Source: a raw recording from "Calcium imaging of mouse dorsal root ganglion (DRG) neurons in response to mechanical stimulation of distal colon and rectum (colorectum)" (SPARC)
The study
The authors image DRG neurons, ex vivo and still connected to the distal colon and rectum, to characterize how colorectal afferents respond to mechanical stimuli (distension, mucosal shear) and to chemical stimuli, and where in thoracolumbar and lumbosacral DRGs they lie.

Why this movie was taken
It is one of many routine recordings across mice, ganglia and stimuli, not chosen for what it shows. S1 DRG, female mouse, 19.5 weeks, zymosan group (treatment not detailed). VGLUT2 sensory neurons express GCaMP6f (brighter when calcium rises); widefield. The file name indicates mucosal shear, fluid flow along the colorectal lining; onset times are not recorded. Only a small share of a ganglion's neurons serve the colon. Top: fluorescence, reduced in size. Bottom: same field, aligned, each spot's rise over its baseline relative to its surroundings (black none, white 4%), lightly smoothed in space and time. It hides field-wide changes; focus shifts, movement or debris can light it up, and rings or crescents during shifts are probably dust. 175 frames, 0 to 34.8 s, one in 12 kept, so brief events may be missed. Scale not recorded; the record's pixel size and frame rate do not fit this file.

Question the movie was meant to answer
Do any neurons in this ganglion change their calcium signal during the recording with mucosal shear, and if so which and when?

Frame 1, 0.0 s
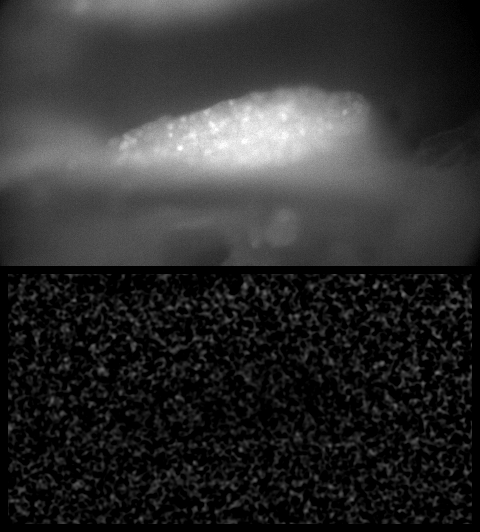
The S1 dorsal root ganglion holds the cell bodies of sensory neurons whose axons run out to pelvic targets, including the colorectum, and centrally to the sacral spinal cord. VGLUT2 marks glutamatergic neurons, which make up most DRG afferents, so GCaMP6f labels far more cells than those serving the gut. When flow shears the mucosa, sensitive endings depolarize, either directly or probably through signals from the epithelium. Spikes travelling up the axon can invade the soma and open voltage-gated calcium channels; the calcium entering there binds GCaMP6f. A responding colonic afferent should therefore appear as one soma brightening within a fraction of a second and fading over seconds as calcium is cleared, among silent neighbours. Zymosan can sensitize colorectal afferents in other work, but this single recording cannot test that.

At the start the ganglion appears quiet. Many rounded somata are resolved, especially along its upper margin and at the tapered end, over a diffuse glow from deeper cells. The brighter somata need not be active: indicator level, resting calcium and depth all set baseline brightness. The change map shows only fine noise, as strong outside the ganglion as inside, with no soma-sized rise.

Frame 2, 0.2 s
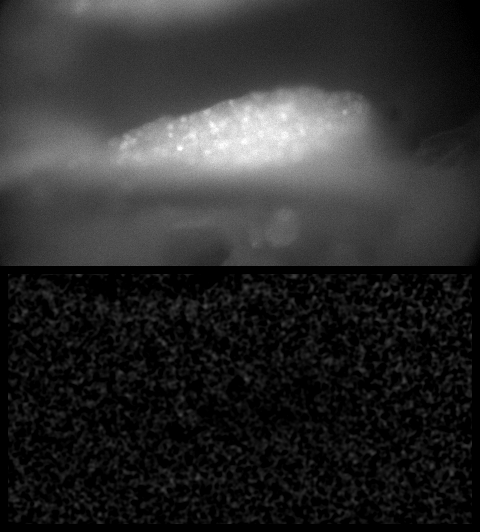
The ganglion's neurons stay at rest over these 0.2 s: no soma rises above its neighbours, and the same bright cells along the upper margin and tapered end keep their places and relative brightness. GCaMP6f would already show the start of a spike burst on this timescale, so no resolved neuron has begun a large calcium rise. A single spike, or firing in a deep cell blurred into the glow, could still go undetected.

The change map's speckle is fainter than before, but it fades outside the ganglion too, so this is noise averaging out rather than neurons falling silent. The quiet fits either flow that has not yet started or a ganglion in which few cells serve the mucosa; without an onset time, the two cannot be separated. This interval mainly serves as a baseline for judging later rises.

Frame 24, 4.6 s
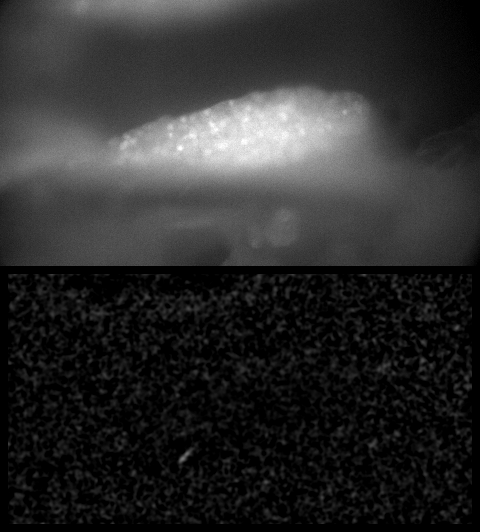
The ganglion's neurons remain at resting calcium through 4.6 s: no resolved soma brightens and then decays, and the bright cells keep their positions and relative brightness. If shear has already begun, it has not driven a detectable spike burst in any resolved cell. The indicator should reveal such a burst within this window, though weak firing or a deep cell could still be missed.

The one clear change lies outside the neuron-packed tissue, just beyond the ganglion's lower margin. It is a thin streak rather than a rounded soma, present by 1.6 s and still there at 4.6 s, and it turns from nearly level to oblique. A calcium rise in a fixed axon should not rotate, so this is probably a loose fibre or debris moving in the bath. It might hint at fluid movement there, but does not date flow in the colon. Faint flecks near the blunt end barely exceed the noise and do not mark a responding neuron.

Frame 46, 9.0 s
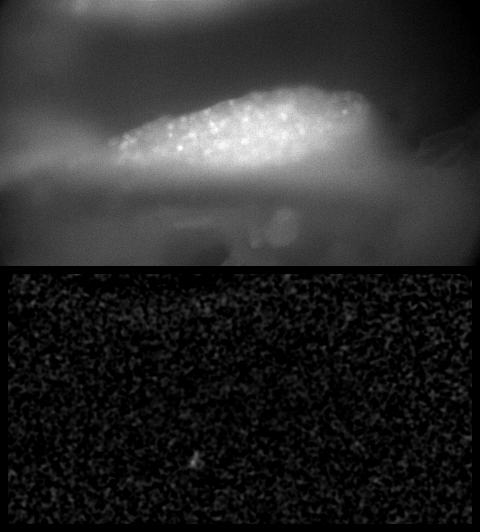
The ganglion's neurons stay at resting calcium through 9.0 s, with no resolved soma rising and decaying the way a spike burst would make it. The somata stay as sharp as at the start, so a loss of focus is not hiding a response. If shear is under way, the afferents it drives are probably absent from the resolved cells, firing too weakly, or lying too deep.

The streak beyond the lower margin swings back and forth rather than turning once, lying flatter at 5.4 s, oblique again at 6.0 s, then steeper and more compact by 9.0 s. Because it stays in nearly one place, it is probably a fibre or tissue strand tethered at one end and swaying in the bath, which further weakens a neuronal explanation.

A faint patch at the blunt end's edge appears at 6.0 and 7.6 s but nearly vanishes between them. Slight movement of that steep bright border explains it better than a neuron's calcium transient.

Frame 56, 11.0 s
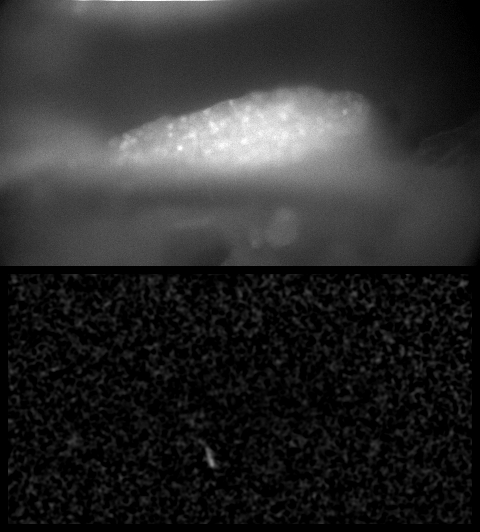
The ganglion's neurons still hold resting calcium through 11.0 s. No resolved soma brightens and then fades, and the change map stays at noise level across the neuron-packed tissue, so any shear-evoked input reaching this ganglion remains below what these cells report. Weak firing and deep cells are still not excluded.

The strand beyond the lower margin keeps swaying. It holds one tilt to 10.2 s, is nearly upright at 10.4 s, then leans the opposite way from 10.6 to 11.0 s. Its far end shifts toward the blunt end of the ganglion while the end nearer the ganglion moves less, which supports a tether on that side. The quick flip suggests bath motion or tissue movement, not axonal calcium.

A thin curved line at the blunt end's border appears at 9.4 to 9.6 s and has nearly gone by 10.0 s. Its shape and place on a steep bright edge again suggest slight movement, not a neuron firing.

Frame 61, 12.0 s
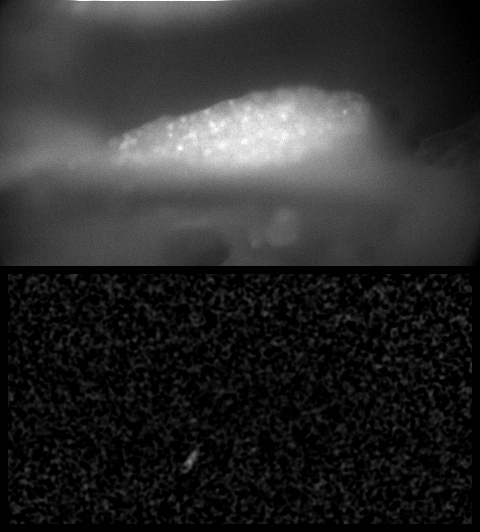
The ganglion's neurons remain at resting calcium through 12.0 s, so any shear-driven firing is still missing, too weak or too deep to register. The resolved somata keep their places and relative brightness, and none produces a rise that persists and then decays. A faint fleck at 11.2 s lies beyond the blunt end rather than on a soma, and it does not last.

The strand below the ganglion swings back. It still leans as before at 11.2 s, blurs while crossing the upright position at 11.4 to 11.6 s, and leans the opposite way by 11.8 to 12.0 s. Its far end sweeps toward the tapered end while the end nearer the ganglion moves much less, which strengthens the tether reading. The ganglion itself hardly moves, so the strand is probably swaying in the bath rather than being carried by the tissue. This motion does not reveal when shear began in the colon.

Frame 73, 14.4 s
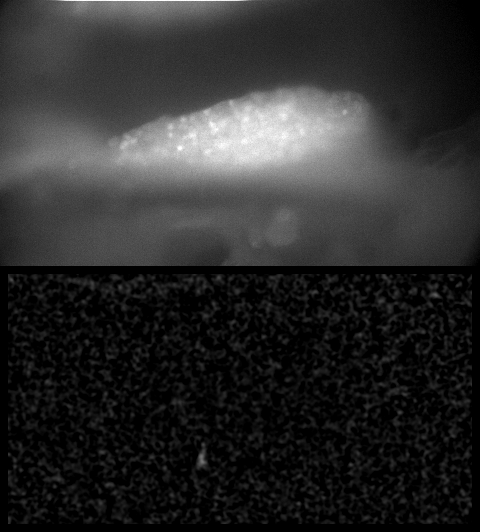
The ganglion's neurons show no convincing calcium rise through 14.4 s: the resolved somata keep their relative brightness, and none gives a rounded increase that persists and then decays. The closest candidate is a small irregular patch at the blunt end's border, faint at 13.6 s, clearer at 14.0 s and gone by 14.4 s. A brief, weak transient in a cell at that edge cannot be fully excluded. However, the patch sits on or just beyond the steep bright margin, where earlier flickers appeared, and does not match a resolved soma, so slight tissue movement remains more likely.

At 13.2 s the fluorescence of the whole field, including tissue without labelled somata, drops by about 2 to 3% for one view and recovers at once. A dip shared by neurons and their surroundings is illumination or optics, not neurons losing calcium together.

The strand below the ganglion keeps swaying. Its far end leans toward the tapered end at 12.0 s, slightly toward the blunt end by 12.8 s, back again at 13.2 to 13.6 s, and is nearly upright at 14.4 s. These quicker reversals fit irregular bath motion. Any shear-driven firing therefore remains undetected here.

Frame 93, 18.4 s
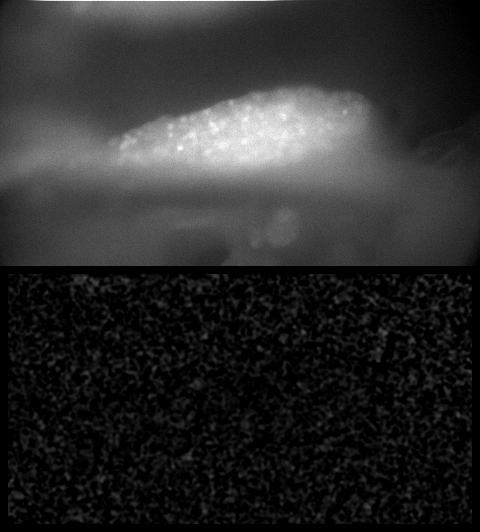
The ganglion's neurons still show no spike-driven calcium rise through 18.4 s: no soma brightens and then decays. The somata stay as sharp as before, so weak transients are no harder to detect than earlier. Averaged over a second or more, one fixed soma-sized area in the upper tapered half has edged up by roughly half a percent against its surroundings since about 14 s. That creep is too small to see in single views and too slow for a spike burst, so it is not yet evidence of firing.

The strand below the ganglion leans its far end toward the blunt end at 15.0 s and toward the tapered end by 15.8 to 16.8 s. It stands nearly upright at 17.0 to 17.6 s, blurs to a diffuse spot at 17.8 to 18.0 s, and is only a faint trace at 18.4 s. It has probably tilted or drifted out of focus, since fading after repeated swings is not a neuron's recovery. A faint elongated fleck at the blunt margin at 18.4 s again suggests edge movement. Any response to shear remains undetected.

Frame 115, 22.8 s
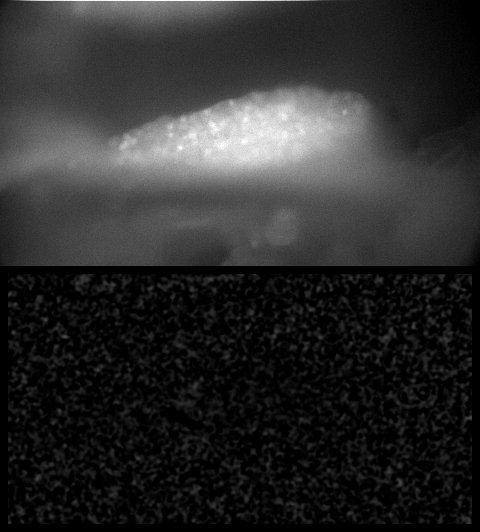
The ganglion's neurons remain near resting calcium through 22.8 s, with no resolved soma producing a rise and decay. The fixed soma-sized area in the upper tapered half keeps creeping up, to about 1% above its surroundings. One cell slowly gaining calcium could do this, but so could a slow change in focus or in overlying tissue, and there is no transient to mark firing. A separate faint patch at 20.6 s, lower in the tapered half, is gone by 21.4 s.

At 18.6 to 18.8 s the whole field again dims by about 2 to 4% and recovers, in tissue without labelled somata as well as in the ganglion, so neurons are not the cause.

The strand below the ganglion shows again as a short oblique streak at 19.2 to 19.8 s and is lost at 20.0 s. From 20.6 s an elongated area of reduced signal lies across the adjoining tapered half, nearly level at first and oblique by 22.8 s. It is probably the same strand, now lying over the bright ganglion and blocking its light, rather than a row of neurons losing calcium.

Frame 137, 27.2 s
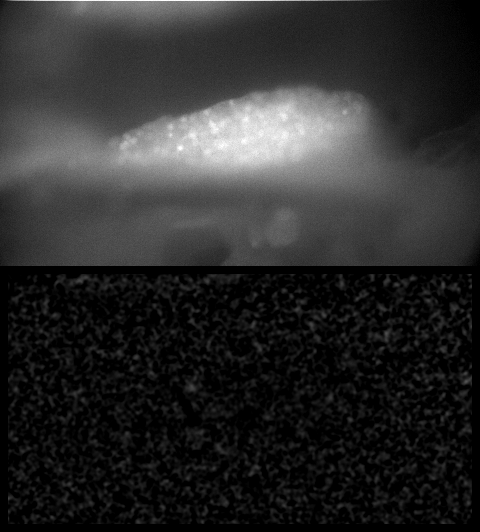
The ganglion's neurons stay near resting calcium through 27.2 s: the resolved somata keep their places and relative brightness, and none shows a clear rise followed by decay. Any firing driven by shear is still absent, too weak or too deep to detect.

The recurring faint patch in the upper tapered half is one fixed, soma-sized area. It seems to come and go between single views only because it is close to the noise; averaged over two seconds it climbs steadily, to about 1.2% above its surroundings. Such a smooth ramp over many seconds, without peaks, is unlike a spike burst. It could be a slow calcium gain in one cell, but a slow optical change is at least as likely.

The elongated area of reduced signal beside it swings from oblique to steep at about 26 to 27 s and now reaches farther up the tapered half. A change of tilt like this means an object is moving over the surface, probably the strand, not neurons falling silent.

Brief flecks at 25.0 and 26.4 s lie just beyond the blunt end, outside the resolved neurons, and neither lasts into the next view.

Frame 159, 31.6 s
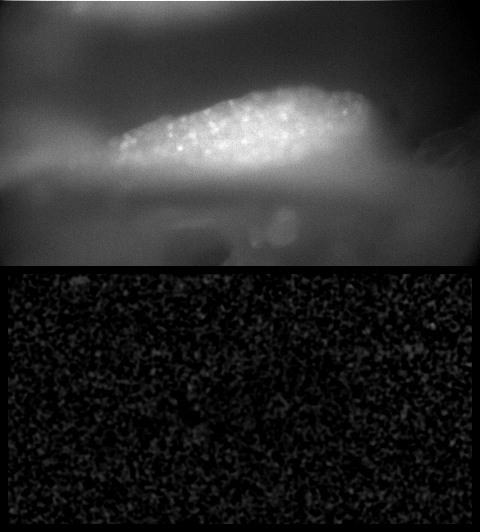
The ganglion's neurons remain near resting calcium through 31.6 s: the resolved somata keep their places and relative brightness, and none clearly rises and then decays as a spike burst would make it. With only about three seconds left, any shear-evoked firing is still absent, too weak or too deep to detect.

The fixed soma-sized area in the upper tapered half stays about 1.2 to 1.3% above its surroundings, with no peak or fall. Two smaller faint patches now flank the elongated area of reduced signal, one beside it and one at its lower end, the latter clearest at 29.4 s. That area has stopped swinging and keeps one tilt and place from about 28 s, as a strand settled on the surface would. The two patches next to it are probably caused by the strand. The upper area lies clear of it and began to brighten before it arrived, so one cell slowly gaining calcium remains possible there, though nothing resembles a burst.

A fleck at the blunt margin at 28.0 s is gone by 28.6 s, again where edge movement is the likelier cause.

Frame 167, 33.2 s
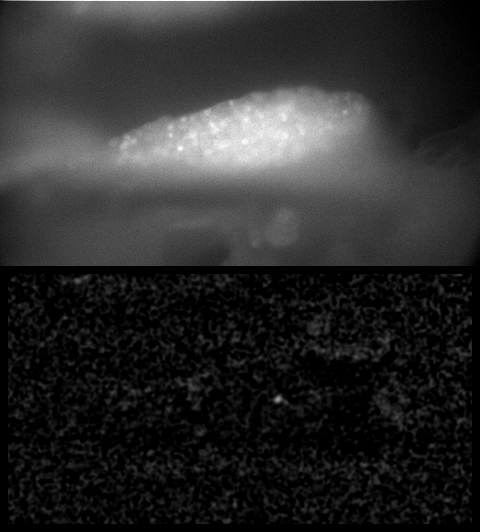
One neuron in the middle of the ganglion is now probably raising its calcium. A compact, soma-sized spot appears faintly at 32.2 s, is barely distinct at 32.4 to 32.6 s, and returns in the same place at 33.0 s, reaching about 3% above the rest of the ganglion at 33.2 s. It sits on a modestly bright cell beside a brighter soma. Staying fixed while its neighbours stay flat fits one afferent firing a weak burst, then a stronger one. Whether it serves the colon or was driven by shear is unknown, and no decay has been seen yet.

Tissue movement is a poor alternative, because the ganglion shifts far too little to produce a rise this large at that place. From about 32.4 s the whole field dims by roughly 2%, tissue without labelled somata included, so that change is optical; the spot rises against it. By 33.2 s faint gains line the blunt half's upper margin and lie beyond its end, again at steep edges rather than on somata. The fleck just beyond the blunt end at 32.4 to 32.6 s again looks like edge movement.

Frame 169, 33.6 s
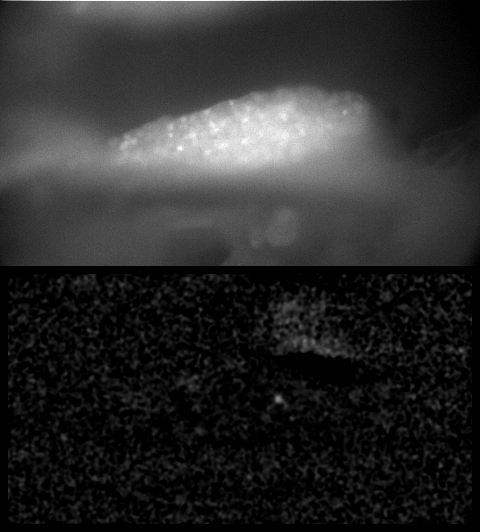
The neuron in the middle of the ganglion probably reaches its calcium peak now. Its compact, soma-sized spot stays in the same place at about 3% through 33.4 s and has slipped to a little over 2% by 33.6 s. A peak this short fits calcium entering during a brief burst and then starting to be cleared, though one lower view is not yet a decay. Whether the cell serves the colon, or fired because of shear, remains unknown.

The upper margin of the blunt half dims sharply by 33.4 s while a diffuse glow appears just beyond it, and both shift toward the tapered end by 33.6 s. Neurons would not lose calcium together in a travelling patch, so something out of focus is probably drifting over that margin and scattering its light. The spot stays fixed as the shading passes, which strengthens the neuronal reading without proving it.

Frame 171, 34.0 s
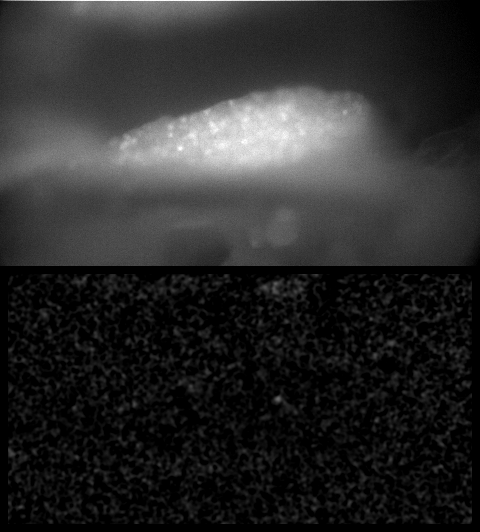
The neuron in the middle of the ganglion is now probably clearing calcium: its spot stays in the same place but weakens from 33.6 to 34.0 s, to a little over half of its peak. A fixed soma rising, peaking and then fading over about a second fits a short spike burst followed by calcium extrusion and buffering, with the indicator's own unbinding adding to the lag. The spot is still well above the noise, so the decay is incomplete.

The drifting shading leaves at the same time. The dark area on the upper margin shrinks by 33.8 s and is gone by 34.0 s, while the glow beyond it retreats farther from the ganglion. This supports something out of focus passing by. Because the spot fades as this object leaves, some optical contribution remains possible, though the spot appeared first and never moved. Whether shear drove this cell is still unknown.

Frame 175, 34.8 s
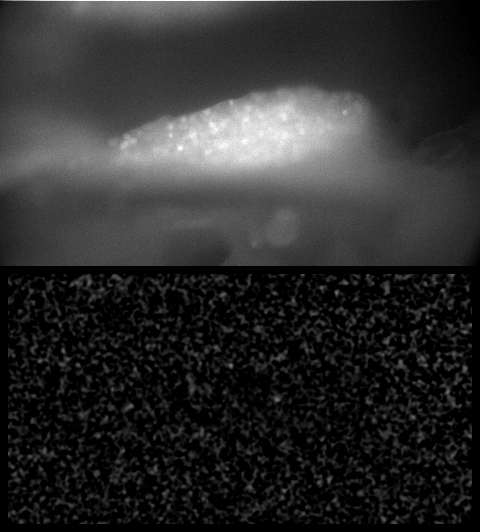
The neuron in the middle of the ganglion probably keeps part of its calcium rise to the end. After falling to a little over half of its peak, its spot holds at about 2% in the same place through 34.4 to 34.6 s. Continued low-rate firing or a slow phase of extrusion could sustain such a shoulder. The spot reads about 1.5% at 34.8 s, but noise in the change map rises everywhere in that last frame, so no further decay can be read from it. The glow of the passing object is gone by 34.2 to 34.4 s and the field as a whole has brightened most of the way back, yet the spot remains, so neither is a likely cause.

Flecks at the blunt margin at 34.2 to 34.4 s recur where movement was suspected. The fixed area in the upper tapered half stays about 1.5% up, still without a peak.

The recording therefore offers one probable responder, from about 33 s, with a rise, a peak and a partial decay, but no known link to shear or the colon. The slow area in the tapered half is a weak and doubtful second candidate. The other resolved neurons show no convincing response.

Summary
In this S1 ganglion, sensory neuron cell bodies receive spikes from peripheral endings, including some in the colorectum. Spikes that invade a soma open calcium channels, and GCaMP6f brightens, then dims as calcium is cleared. From 0 to about 32 s no resolved neuron showed a rise and decay, and the somata kept their places, sharpness and relative brightness. One soma-sized area in the upper tapered half crept up by about 1.5% from about 14 s to the end without a peak, which is unlike a spike burst.

Beyond the lower margin, a probably tethered strand swayed from about 1.5 s and was lost at 20.0 s. From 20.6 s an elongated shadow, probably the same strand, lay over the tapered half, swung once at 26 to 27 s and then settled. Flecks at the blunt margin are more likely movement. The whole field dimmed by 2 to 4% at 13.2 s, at 18.6 to 18.8 s and from about 32.4 to 34 s; tissue without labelled somata dimmed too, so this is optical.

One fixed, soma-sized spot mid-ganglion appeared faintly at 32.2 s, peaked at about 3% at 33.2 to 33.4 s, fell to a little over half by 34.0 s and then held near 2%, probably one neuron's calcium transient. Something out of focus drifted past the upper margin at about 33.4 to 34.0 s, but the spot preceded and outlasted it.

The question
The movie answers this partly. One neuron in the middle of the ganglion probably raised its calcium, first hinted at 32.2 s, clear at 33.0 s, peaking at 33.2 to 33.4 s and still up by 1.5 to 2% at the end. It is by far the largest local change among the ganglion's cells, and the ganglion's small movements are far too slight to produce it. No other resolved soma shows a convincing transient; the slow area in the tapered half is doubtful. The frames at 11.0 and 18.4 s are representative of the quiet period. Without onset times or identified colonic cells, the movie cannot show that shear drove the rise. Brief, weak or deep responses may have been missed.

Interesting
1. The candidate neuron peaked briefly, lost almost half of its rise within about 0.6 s, then held. This could mean a short burst followed by low-rate firing, or slow late clearance; background glow probably dilutes the true size. At the same place, a recording of this ganglion labelled as distension shows no clear rise. That would suit a mucosal afferent, a class reported for about a fifth of S1 colorectal afferents [PMC6513768], but the stimulus timing is unknown in both recordings. Confidence is moderate that it is a neuron and low that it is colonic. Repeated, time-stamped shear and distension, retrograde labelling from the colon and a nerve block would test it.

2. The candidate rose alone while its neighbours stayed flat. In other work, colonic inflammation strongly increases coupling among satellite glia around different neurons [PMC4602093], and a gap-junction blocker reduces how many DRG neurons respond to nerve stimulation [PMC9330736]. No spread to neighbours is visible here, but one weak event is little evidence. Comparing paired activation in zymosan and control ganglia, with and without gap-junction blockers, would test it.

3. Some somata stayed much brighter than their neighbours throughout. They may express more indicator, lie shallower or hold higher resting calcium; the movie cannot separate these, and I lean toward expression and depth. A calcium-insensitive reference fluorophore, followed by high potassium to check viability, would help. It would also show whether the silent cells can respond and whether the slow creep in the tapered half is calcium or optics.

